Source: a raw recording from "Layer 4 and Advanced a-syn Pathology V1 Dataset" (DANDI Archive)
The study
Alpha-synuclein preformed fibrils, which seed Lewy-like aggregates, were injected into mouse primary visual cortex (V1). Neuronal calcium was then imaged in living mice, in layer 4 at 3-6 months and, in another mouse line, at an advanced stage of pathology.

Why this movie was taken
It is one of many recordings in the collection, a spontaneous activity run in Scnn1a-Cre:GCaMP8s mouse 1459, 4 months after injection. The file does not say whether this mouse received fibrils or was a control. Two-photon imaging shows GCaMP8s, targeted mainly to layer 4 excitatory neurons; it brightens when they fire and does not label aggregates. Left: fluorescence at fixed contrast. Right: the same field as dF/F above each pixel's 30th percentile in this clip, black 0% to white +103%; fine speckle is noise and embossed edges are tissue motion. The clip is a 59.6 s excerpt (raw frames 1529-2128 of 3000, at 10 Hz), with 4 frames averaged into each of 150, so one per 0.4 s and faster events are blurred. Frames were rigidly aligned, smoothed and downsized; bleaching is uncorrected. Scale is not recorded, and the picture may be rotated or mirrored. The excerpt was not chosen for its content.

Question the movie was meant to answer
Which cells in this V1 field change in calcium signal during a spontaneous run, when, and how are they distributed?

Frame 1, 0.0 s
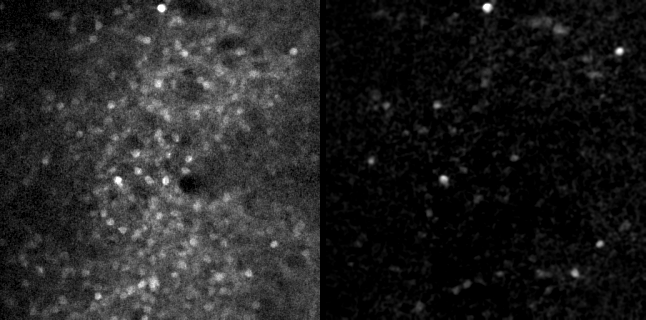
The field holds excitatory neurons of mouse primary visual cortex, mostly layer 4 cells that carry GCaMP8s through Scnn1a-Cre. In V1, layer 4 is the main target of visual thalamic input and also receives dense recurrent excitation, so its neurons can fire without a controlled stimulus, with arousal and cortical state setting how much. Spikes open voltage-gated calcium channels, calcium binds the sensor, and the soma brightens, then dims as calcium is pumped out. The run asks which cells do this, when, and whether neighbours do it together. Aggregates are unlabelled and this mouse's treatment is unknown, so pathology cannot be read from these signals.

Labelled somata crowd a central band over diffuse signal, probably neuropil plus out-of-focus cells; the sharp dark hole beside them is probably a blood vessel. The dimmer flanks may reflect weaker expression or optical access rather than silence.

At this moment activity is sparse. About five well-separated somata stand clearly above their own baselines, with several weaker ones, and most of the population is near baseline. Some bright somata, including one next to the vessel, show little dF/F, so their brightness more likely reflects high sensor content or steady calcium than a current transient. One frame cannot show whether the active cells are rising or decaying.

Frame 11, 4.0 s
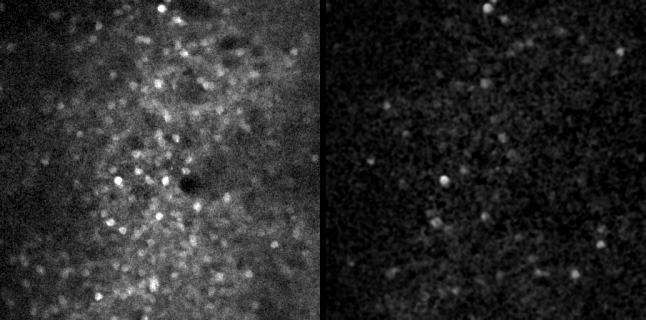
Different neurons take turns being active here, while a few keep calcium raised throughout. The cell at the upper flank fades over the 4 s, the one at the top edge falls to about half its peak by 3.2 s and then starts back up, and a weaker upper soma drops to near baseline by about 2 s. New cells rise meanwhile: a neighbour of the top cell and one in the central band peak near 3 s and then weaken, a soma below the vessel brightens from 2 s and stays raised, and another lower in the band appears by 4 s.

One soma in the band stays elevated throughout and is strong again at 4.0 s. In other work GCaMP8s signals from brief firing decay in roughly a second or less, so this probably means repeated spiking, though slow calcium clearance is possible.

The onsets are staggered and scattered, arguing against one shared burst. Between 3.2 and 4.0 s a faint field-wide haze grows. The vessel lumen stays dark, so the added signal comes from the tissue itself, probably synchronous neuropil input, although a change in excitation light is not excluded.

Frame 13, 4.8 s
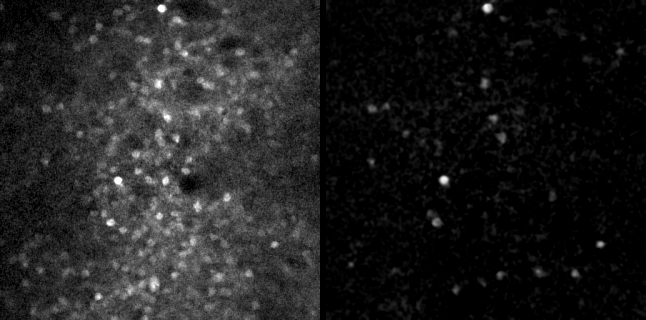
Activity keeps passing between scattered neurons while the diffuse signal falls back. A soma on the flank opposite the vessel and another in the upper central band rise by 4.4 s and remain raised at 4.8 s, probably after new spiking. Meanwhile the upper-flank cell on the vessel side and a band soma just below vessel level fade, the latter nearly to baseline, as expected when firing slows and calcium is cleared. The persistently active band soma remains among the strongest. The top-edge cell is bright again, and renewed firing is likely.

The haze weakens at 4.4 s and is gone by 4.8 s, without a matching rise and fall across the somata. It changed across nearly the whole tissue at once while the vessel lumen stayed dark and cell outlines stayed as sharp as before, so a short neuropil event fits better than a focal shift. In other V1 work neuropil signals are strong with GCaMP8 sensors [PMC10060165] and coherent over at least 200 µm [PMC5519560]. A change in excitation light would look similar, so faint dimming that follows the haze should not be read as silencing.

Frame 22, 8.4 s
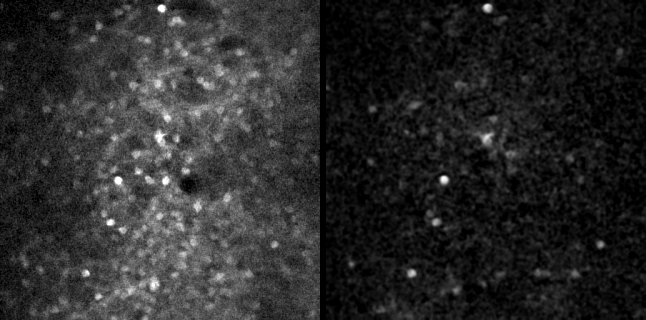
A previously quiet soma low on the band's outer edge, away from the vessel, fires strongly: its calcium jumps between 4.8 and 5.6 s, stays high to about 6.4 s, then declines but remains raised at 8.4 s. The fast rise and prolonged fall suggest a burst followed by weaker firing, although a large calcium load could also slow recovery. Its neighbours do not rise with it, so local recruitment looks weak.

The persistently active band soma dips at 5.6 s and recovers by 6.0 s, which favours repeated spiking over merely slow clearance. The close pair below it stays moderately raised, while the upper-band soma active at 4.8 s falls back.

At 8.4 s an irregular patch above the vessel brightens, including a soma in raw fluorescence, as diffuse signal rises. Clustered cells and their processes may be activating together, but embossed edges nearby make tissue motion a possible contributor.

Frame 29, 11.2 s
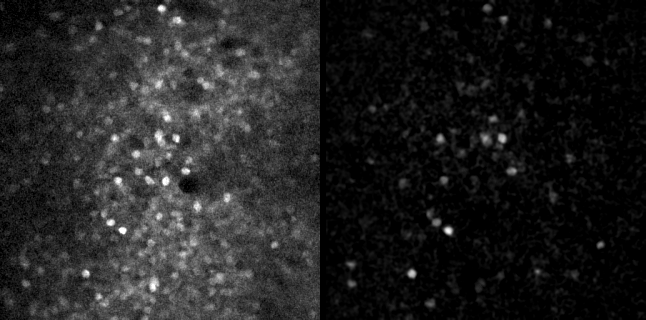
A loose group of neurons above the vessel becomes active together, the first sign of local clustering here. The irregular patch resolves into discrete somata: one is already bright at 8.4 s, and its immediate neighbour rises between 8.8 and 9.2 s and stays raised to 11.2 s as diffuse signal falls. That favours real activity over motion as the main source of the patch. Other somata across the band at this level join at 8.8-9.6 s, and one beside the vessel joins by 10.8 s. Shared thalamic or recurrent input could produce this, but staggered onsets argue against a single synchronous volley.

The low outer-edge soma, far from the group, climbs back to a peak at 9.2-9.6 s just as the group is being recruited, then declines. That points to renewed spiking, perhaps under the same drive, rather than slow clearance alone.

The cell adjoining the close pair jumps at 9.6 s and stays strong, probably through sustained spiking, while the pair does not surge with it. The persistent band soma instead fades steadily after 8.8 s to a weak signal, as if its firing is slowing.

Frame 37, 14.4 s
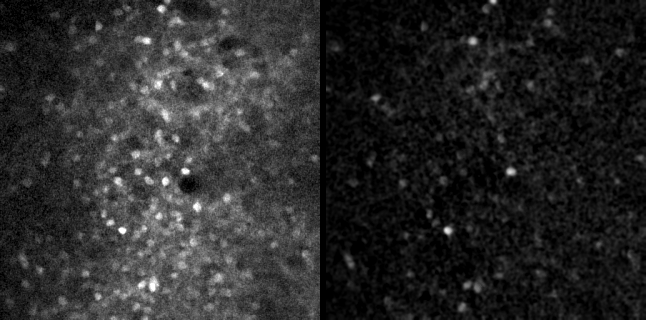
The loose group above the vessel falls quiet. Its somata are still bright at 11.6 s, then dim over the next 1-2 s, until only faint signal remains at 14.4 s. Their staggered recruitment thus ends in a more shared decline, probably as common input or local recurrent drive wanes. The vessel-side soma follows its own course: after a small dip it climbs by 12.4 s, peaks near 13.2 s and stays raised, so it is probably still spiking after the group has stopped.

Elsewhere, the low outer-edge soma decays almost to baseline by 14.0 s. The cell adjoining the close pair, in decline since about 10.8 s, reaches its trough near 13.2 s and then climbs again through 14.4 s, suggesting renewed firing, while the pair fades. Activity also moves to scattered cells: an upper-band soma appears by 14.0 s and strengthens, and two neighbours low in the band rise.

Diffuse signal grows from 13.2 s. Because the vessel outline sharpens and some flank cells look stretched at 14.4 s, motion or a focal shift may contribute, so weak new flank signals remain uncertain.

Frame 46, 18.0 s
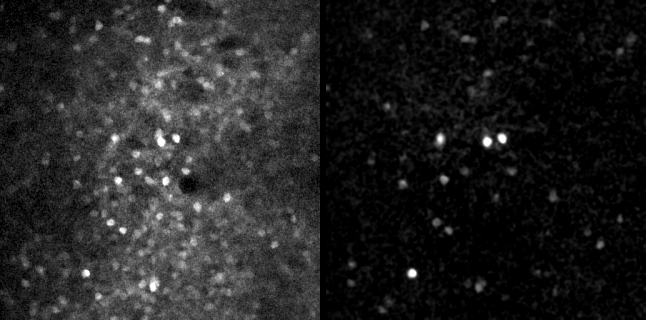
Four neurons fire almost together, the tightest co-activation so far. Three lie at one level across the band just above the vessel, two of them close neighbours; the fourth is far away, low on the outer edge. All are near baseline at 16.8 s, rising at 17.2 s and strongly raised by 17.6 s, in raw fluorescence too, and they stay high at 18.0 s, so bursts with continued spiking are likely.

The same four cells also rose or rebounded within about a second of one another near 9 s, then more weakly and in steps. Their traces over the first 16 s already tracked one another (mean correlation about 0.6; typical pair near 0.05), so this is a recurring subset rather than one coincidence. Somata between them do not surge, which suggests selective shared input or recurrent connections rather than a spreading wave, but co-activity alone cannot show which. Their order is unresolved, and the brightest reach the display limit. Diffuse signal falls by 18.0 s while these somata stay bright, so a focal shift is an unlikely cause.

Before this, earlier activity wanes. The vessel-side soma and the cell adjoining the close pair decline over 2-3 s, probably as firing tapers. One of the two low-band neighbours peaks near 15.2-15.6 s, then fades.

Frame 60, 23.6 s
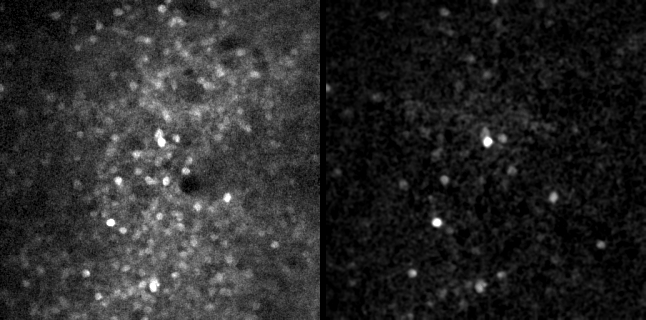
The four co-active neurons part company, so what they shared was mainly an onset. The lone member across the band fades first, down by more than a third at 18.4 s and, after a small rebound at 19.2 s, weak by 20.0-20.8 s; the low outer-edge soma falls to a modest signal over the same time. The two close neighbours outlast them, then diverge: the one nearer the vessel side fades by 21.6 s, while its partner dips by 20.8 s, climbs again by 21.6 s and is very bright at 23.6 s. Because one rises as its neighbour falls, motion or haze cannot easily explain this; renewed spiking is likely. A common input may have started the event, with each cell's own drive and excitability then setting its duration.

Activity meanwhile moves on. The bright soma at the bottom of the band strengthens by 19.6 s, dips at 20.8 s and peaks again at 21.6 s, then eases. One cell of the close pair lower in the band, away from the vessel, jumps between 21.6 and 22.8 s and stays high, probably a burst, while the cell adjoining it stays faint. A soma across the vessel rises more modestly over the same period.

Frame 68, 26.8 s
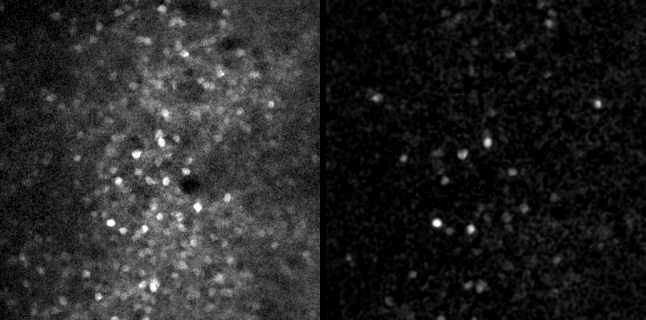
Strong firing continues in two neurons while a new, scattered set comes on. The low-band soma that jumped before 23.6 s stays at or near the display limit for most of the interval and is still strong at 26.8 s. Several seconds of high calcium probably mean sustained spiking, although clipping hides any repeated bursts. The surviving close neighbour above the vessel holds through 25.2 s, then declines gradually, as if its firing tapers. The soma across the vessel fades too. The low outer-edge soma fires strongly again, peaking at 24.4 s before falling to a weak signal by 26.8 s; the fading close neighbour above the vessel gives a smaller bump at that same moment, so part of the earlier four-cell subset briefly re-engages.

Between 25.6 and 26.4 s, a soma in the lower band and one in the band above vessel level rise, joined by cells on both upper flanks; most strengthen to 26.8 s. Weak diffuse signal at 25.6 s subsides while they persist, favouring calcium entry over haze. Their similar timing but wide spacing could reflect shared input or chance. The cell between the two active low-band somata stays weak, so proximity alone does not recruit it.

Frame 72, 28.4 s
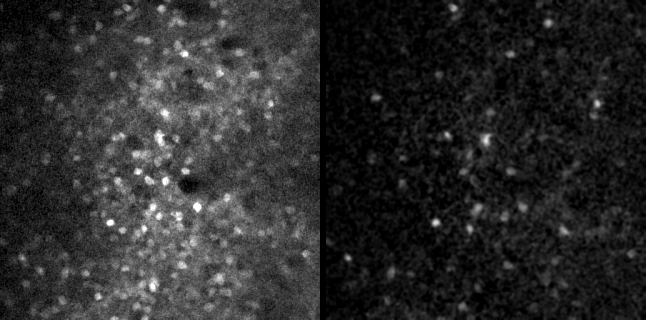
Strong firing gives way to weaker, more widely distributed activity. The low-band soma that had been at the display limit dims over 1-2 s, and its active neighbour holds to about 28.0 s before weakening, probably as spiking tapers and calcium is cleared. The surviving close neighbour above the vessel eases only slightly and is still bright at 28.4 s, about 11 s into an episode that began at 17.2 s; calcium held up this long points to continued spiking. Cells on both upper flanks stay raised.

Recruitment is gradual elsewhere. One lower-band soma near the active pair appears at 27.6 s and strengthens through 28.4 s, as does a cell farther out on the vessel-side flank. Such modest ramps suggest low-rate or accumulating spikes rather than one burst, and their wide spacing again argues against a spreading wave.

Diffuse signal rises by 28.0-28.4 s, most on the vessel-side flank, and the long-active soma above the vessel looks lopsided because a cell touching it also brightens slightly or tissue moves. Small signals appearing only at 28.4 s remain provisional; neuropil input could add to the haze.

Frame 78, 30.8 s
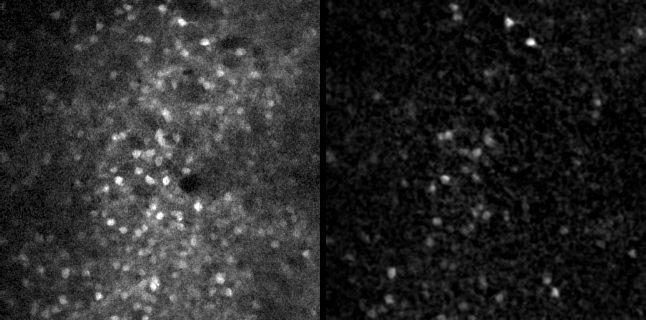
Two nearby neurons near the top edge begin firing almost together as older activity winds down. Both jump between 30.0 and 30.4 s, one slightly ahead and stronger, and both are strong at 30.8 s, also in raw fluorescence, so fast calcium entry during bursts is likely. Shared input or a local connection could explain the coincidence; the small lead could equally reflect different sensor levels or spike counts.

The soma above the vessel that has been active since 17.2 s stays bright to 29.2 s, drops to little more than half that signal by 30.0 s and lingers there, probably as spiking slows. A soma just below it becomes active at 29.6 s and stays raised, and an outer-band soma at vessel level also rises by 29.6 s, while the low-band soma keeps fading. Low in the field, a second close pair starts unequally: one cell rises by 30.0 s, and its partner follows and overtakes it by 30.8 s.

Haze on the vessel-side lower flank subsides after 29.6 s. Several outer-band somata sharpen at 30.8 s as the tissue shifts slightly, so weak signals there are uncertain, but the band soma that was persistently active at the start jumps from near baseline, more than motion of this size is likely to produce.

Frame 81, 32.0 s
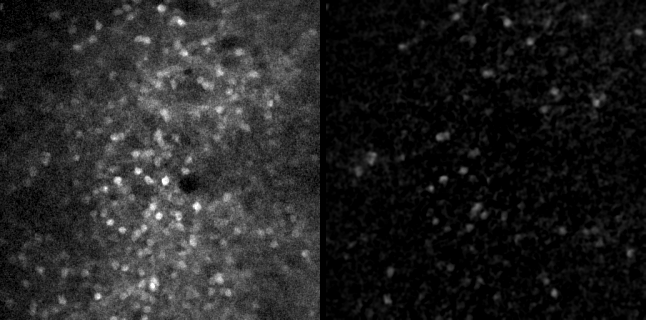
Activity wanes across much of the population, with only a few weak new responses. The two top-edge neurons have brief episodes: the one that led, brightest at 30.8 s, dims by 31.2 s, its partner holds through 31.2 s, and both are weak by 32.0 s. Calcium falling within about a second fits short bursts followed by clearance, unlike the multi-second episodes seen earlier. The low close pair and the low-band soma away from the vessel also fade.

On the flank away from the vessel, two neighbours appear by 31.6 s and strengthen modestly to 32.0 s. A vessel-side upper-flank soma and a weaker cell beside it peak together at 31.6 s, then lose about half their signal by 32.0 s. In the outer band, one soma above vessel level peaks around 31.2-31.6 s and weakens, and the persistent band soma, after its jump at 30.8 s, declines more slowly.

Diffuse signal falls as many somata dim together, so reduced shared drive is plausible, but a slight focal shift could contribute to both the dimming and the weak flank signals.

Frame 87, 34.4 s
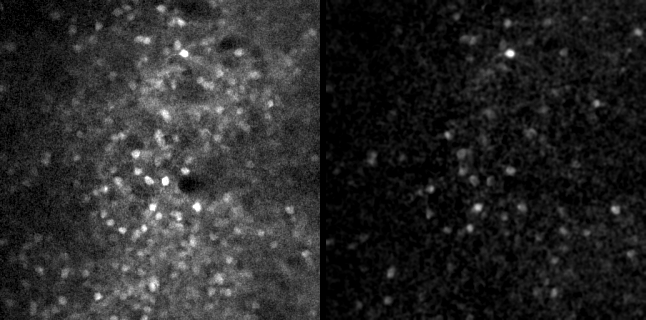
Activity recovers from a brief lull at 32.4 s, led by one upper-band neuron whose calcium climbs in steps. It begins to rise at 32.4-32.8 s, while the rest of the field is still quiet, jumps by 33.2 s, holds level to 34.0 s and steps up again to its brightest at 34.4 s, also in raw fluorescence. In other work GCaMP8s rises well within a second of a brief burst, so this course probably reflects continued spiking with a fresh burst at the end. Faint lines beside the soma at 34.4 s may be calcium-filled dendrites.

Other neurons join singly. A band soma below vessel level climbs from 33.2 to 33.6 s and stays raised; the bright soma just below the vessel rises more weakly alongside it. One at the vessel's upper margin is clearest at 34.4 s, and a distant vessel-side flank cell, weak from 33.2 s, doubles then. Haze peaks near 33.2 s and falls by 34.0 s without them, so motion alone is unlikely.

The two neighbours on the opposite flank dip at 33.2 s and are both raised again at 34.4 s. Their parallel course could be shared drive, but a focal shift could also move two adjoining cells together.

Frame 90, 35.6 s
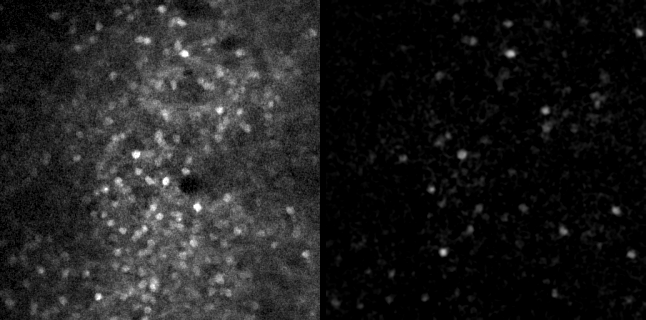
Firing passes from the upper-band neuron to a few scattered cells. The upper-band neuron stays strong to 34.8 s, then eases gradually, still clearly raised at 35.6 s. This decline is slower than clearance after one brief burst, so it is probably still spiking at a falling rate.

A band soma above vessel level, weak at 34.4-34.8 s, brightens to a peak at 35.2 s, also in raw fluorescence, and is already easing at 35.6 s, as after a short burst. Low in the band, another jumps from near baseline between 34.8 and 35.2 s and holds, probably with continued spiking. On the vessel side of the upper band, one soma rises at 34.8 s and strengthens; its neighbour follows weakly at 35.2 s. Shared drive could explain this pairing, but its timing alone shows no connection.

Meanwhile the band soma below vessel level and the one at the vessel's margin fade. Several bright cells near the vessel lose faint, rim-like signals together, so motion probably contributed there. The new somata persist as haze falls at 35.6 s, favouring real calcium entry.

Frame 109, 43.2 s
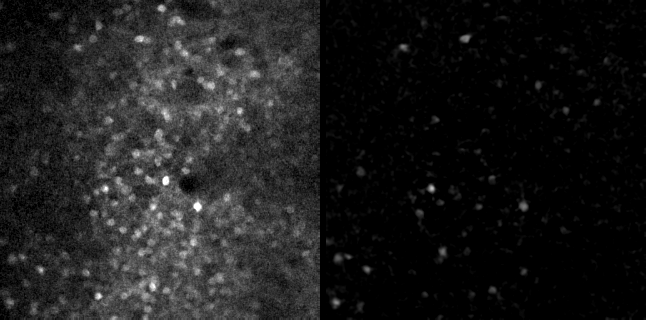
A small group in the outer band, roughly at vessel level, now carries the most prolonged activity. One soma, modestly raised at 35.6 s, jumps at 37.2 s, is highest at 39.6-40.0 s, dips at 42.0 s and is active again by 42.8-43.2 s, so it is probably spiking repeatedly. A close neighbour jumps with it at 37.2 s and stays strong to 40.0 s, then is faint from 41 s; a third cell beside them joins weakly by 39.2 s. Shared local input may favour this cluster, yet the unequal durations suggest each cell's drive differs.

The low-band soma that jumped before 35.6 s stays raised and weakens only slowly, which fits tapering firing. The upper-band neuron, the band soma above vessel level and the vessel-side pair fade by 36.8-38.0 s. The bright soma just below the vessel builds from 39.2 s and stays raised, outlasting the haze that peaks near 40.4 s.

Two upper-band somata peak in turn at 40.0 and 40.4 s and fade by 42.0 s, consistent with short bursts; a low outer-corner cell peaks at 40.8 s and weakens too. At 41.2-42.0 s diffuse signal across the whole field is at its lowest so far, so part of this shared dimming may be neuropil or optics rather than each cell's firing. After that lull, two upper-field cells and several on the lower outer flank emerge at 43.2 s.

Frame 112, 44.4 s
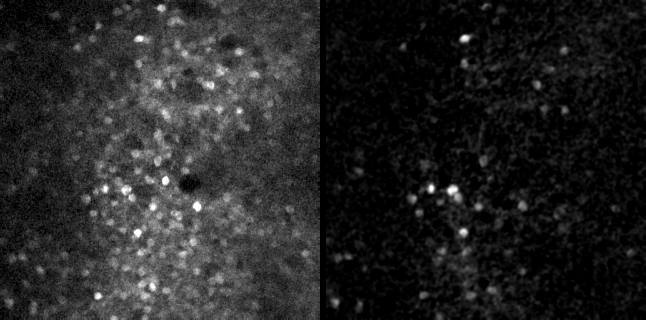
Activity in the outer band at vessel level spreads to more neighbours and intensifies, the clearest local clustering since the group above the vessel. The soma already active there at 43.2 s brightens through 44.4 s. Closer to the vessel, a neighbouring clump rises from near baseline by 43.6 s and is at or near the display limit by 44.4 s, also in raw fluorescence, with a weaker cell touching it. Of two outer-edge neighbours, one joins at 43.6 s and the other, already modestly raised, changes little; both stay moderate. This stepwise climb over about 1 s probably reflects accumulating spikes under shared or recurrent drive, although connections cannot be seen.

Farther down the band, another soma ramps from faint at 43.6 s to strong at 44.4 s. One of the two upper-field cells strengthens while the other fades, and most of the lower outer-flank cells weaken, so drive is not uniform.

Haze spreads at 44.4 s, after the cluster has risen, so it cannot account for those responses; faint signals new in this frame remain provisional.

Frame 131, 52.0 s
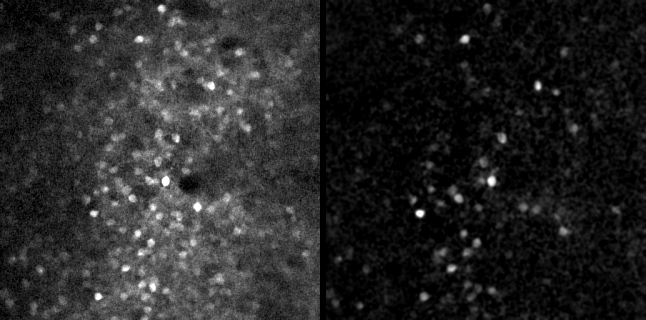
The cluster in the outer band at vessel level becomes a sustained local ensemble, then loses members one by one, while the wider population is also busier: clearly raised somata roughly double, from about 10 to over 20 per frame. By 45.6 s the weak cell touching the bright clump has surged, one outer-edge cell has jumped toward the display limit while the other fades after 44.8-45.2 s, and the soma nearer the vessel strengthens. Most stay high to 49.6 s, probably through repeated spiking under shared or recurrent drive; in barrel cortex, correlated ongoing input to layer 4 neighbours depends mainly on recurrent cortical firing [PMC5027246]. Between 49.6 and 52.0 s the clump and the ramping soma farther down fade, while the outer-edge cell, after a partial dip at 48.0-49.6 s, climbs back to the limit, pointing to renewed firing of its own.

A bright soma beside the vessel activates at 45.2-45.6 s and intensifies through 49.6 s, so a high resting signal does not prevent clear transients. As it and the soma below it rise, a thin process between them lights up at 45.2-46.0 s, probably a dendrite filling with calcium.

In the upper band, a looser vessel-side group is staggered: one cell peaks near 46 s, two others at 49.2-50.8 s, leaving one strong at 52.0 s. Scattered band somata also emerge then; signals on the lower vessel-side flank are less certain because haze rises there.

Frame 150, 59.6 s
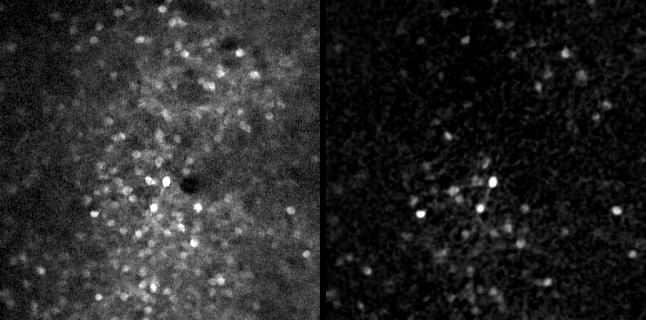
Two neurons beside and just below the vessel fire in quick succession as the population, quieter since about 55 s, starts to pick up again. The vessel-side soma fades from 52.0 to 54.4 s and, apart from a small bump at 57.2 s, stays weak to 58.4 s. It then climbs first, clearly by 58.8 s; the cell below follows at 59.2 s, both in raw fluorescence too. The thin process seen between them at 45.2 s lights up again at 59.2-59.6 s, leaving the base of the vessel-side soma, so it is probably that cell's calcium-filled dendrite. The order and the repeat suggest linked drive but do not show a synapse. By 59.6 s several other band somata, including the earlier clump, rise too; slight motion makes the faintest uncertain.

Of the sustained ensemble, the outer-edge member lasts longest: it dips at 56.0 s and recovers by 57.2 s, again favouring repeated firing. The strong low-band and upper-band cells fade by 56.0-57.6 s, while a few others have short episodes at 53.6-56.8 s. Two far-flank cells on the vessel side take over: one is raised from 56.0 s, the other climbs from 57.2 to 58.4 s, and both persist. The soma just below the vessel and a cell beside it outlast the haze of 52.0 s, so those responses were probably real; one farther out fades by 54.4 s.

The clip therefore ends with shifting activity that is rising, not settled.

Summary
Layer 4 excitatory neurons in V1 receive thalamic and recurrent input. When they spike, calcium enters and GCaMP8s brightens; clearance then dims it. Over 59.6 s only a small, changing subset was strongly active at once. Early on (0-8 s), scattered somata took turns. A loose group above the vessel was recruited in steps at 8.4-10.8 s and faded together by 14.4 s. Three of its cells and a distant outer-edge cell, which had rebounded with them near 9 s, rose almost together at 17.2-17.6 s, then diverged; one stayed bright to about 29 s. Activity then moved among scattered cells, with a lull at 32.4 s and an upper-band neuron climbing in steps to 34.4 s. From 44 to about 54 s raised somata roughly doubled, from about 10 to over 20 per frame, around a sustained ensemble in the outer band that held largely to 49.6 s and shrank to one outer-edge cell. Two neurons near the vessel surged in turn at 58.8-59.6 s as others began to rise. Signals lasting seconds probably reflect repeated spiking under shared drive plus each cell's own input and excitability, but neither drive nor spikes were measured.

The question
Partly answered. Discrete somata change at different times, mostly scattered through the labelled band with fewer on the flanks. Many signals last seconds, and several cells reactivate. Local clusters are clearest at 11.2 s and 44.4-49.6 s; 17.6-18.0 s shows selective co-activation across distance, and 28.4 and 35.6 s the scattered pattern. No spreading wave or whole-field somatic burst is evident. Haze rises within the tissue while the vessel lumen stays dark, so much of it is probably neuropil rather than defocus. Strong somata seen in both raw fluorescence and dF/F are secure; weak signals during haze or motion are not, and slow changes over tens of seconds may include gradual tissue drift. A complete cell list, spike counts and onset order within 0.4 s cannot be obtained, and clipping hides peaks. One clip of unknown treatment says nothing about pathology.

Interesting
1. Four neurons, two of them close neighbours, rose together by 17.6 s while somata between them did not, then decayed differently. The same four had co-activated near 9 s, and two gave a shared bump at 24.4 s; over the clip their correlation (mean 0.64) exceeded every time-shifted shuffle. This looks like a subset sharing input or connections. Confidence is high that they co-activate repeatedly here, low in a lasting assembly, since the set was picked from one event. Test across the full run and other sessions, with faster imaging.

2. Outer-band neighbours stayed active for seconds from 43.2 s, and one cell rebounded by 50.0 s as others faded. Local recurrent drive, shared thalamic input or arousal could sustain them; in barrel cortex, correlated ongoing input to layer 4 neighbours depends mainly on recurrent firing [PMC5027246]. Confidence is high in the clustering, low in its cause. Test with pupil and running records, thalamic silencing and targeted holographic stimulation.

3. A thin process lit up between the same two somata at 45.2-46.0 s and again at 59.2-59.6 s, each time as both became active; in the second event the vessel-side cell led. It is probably a dendrite carrying calcium during strong spiking; a connection is unproven. Confidence is high that it is neuronal, moderate that it belongs to the vessel-side cell. Test with a high-resolution z-stack, faster imaging and single-cell stimulation, then paired recording for a synapse.

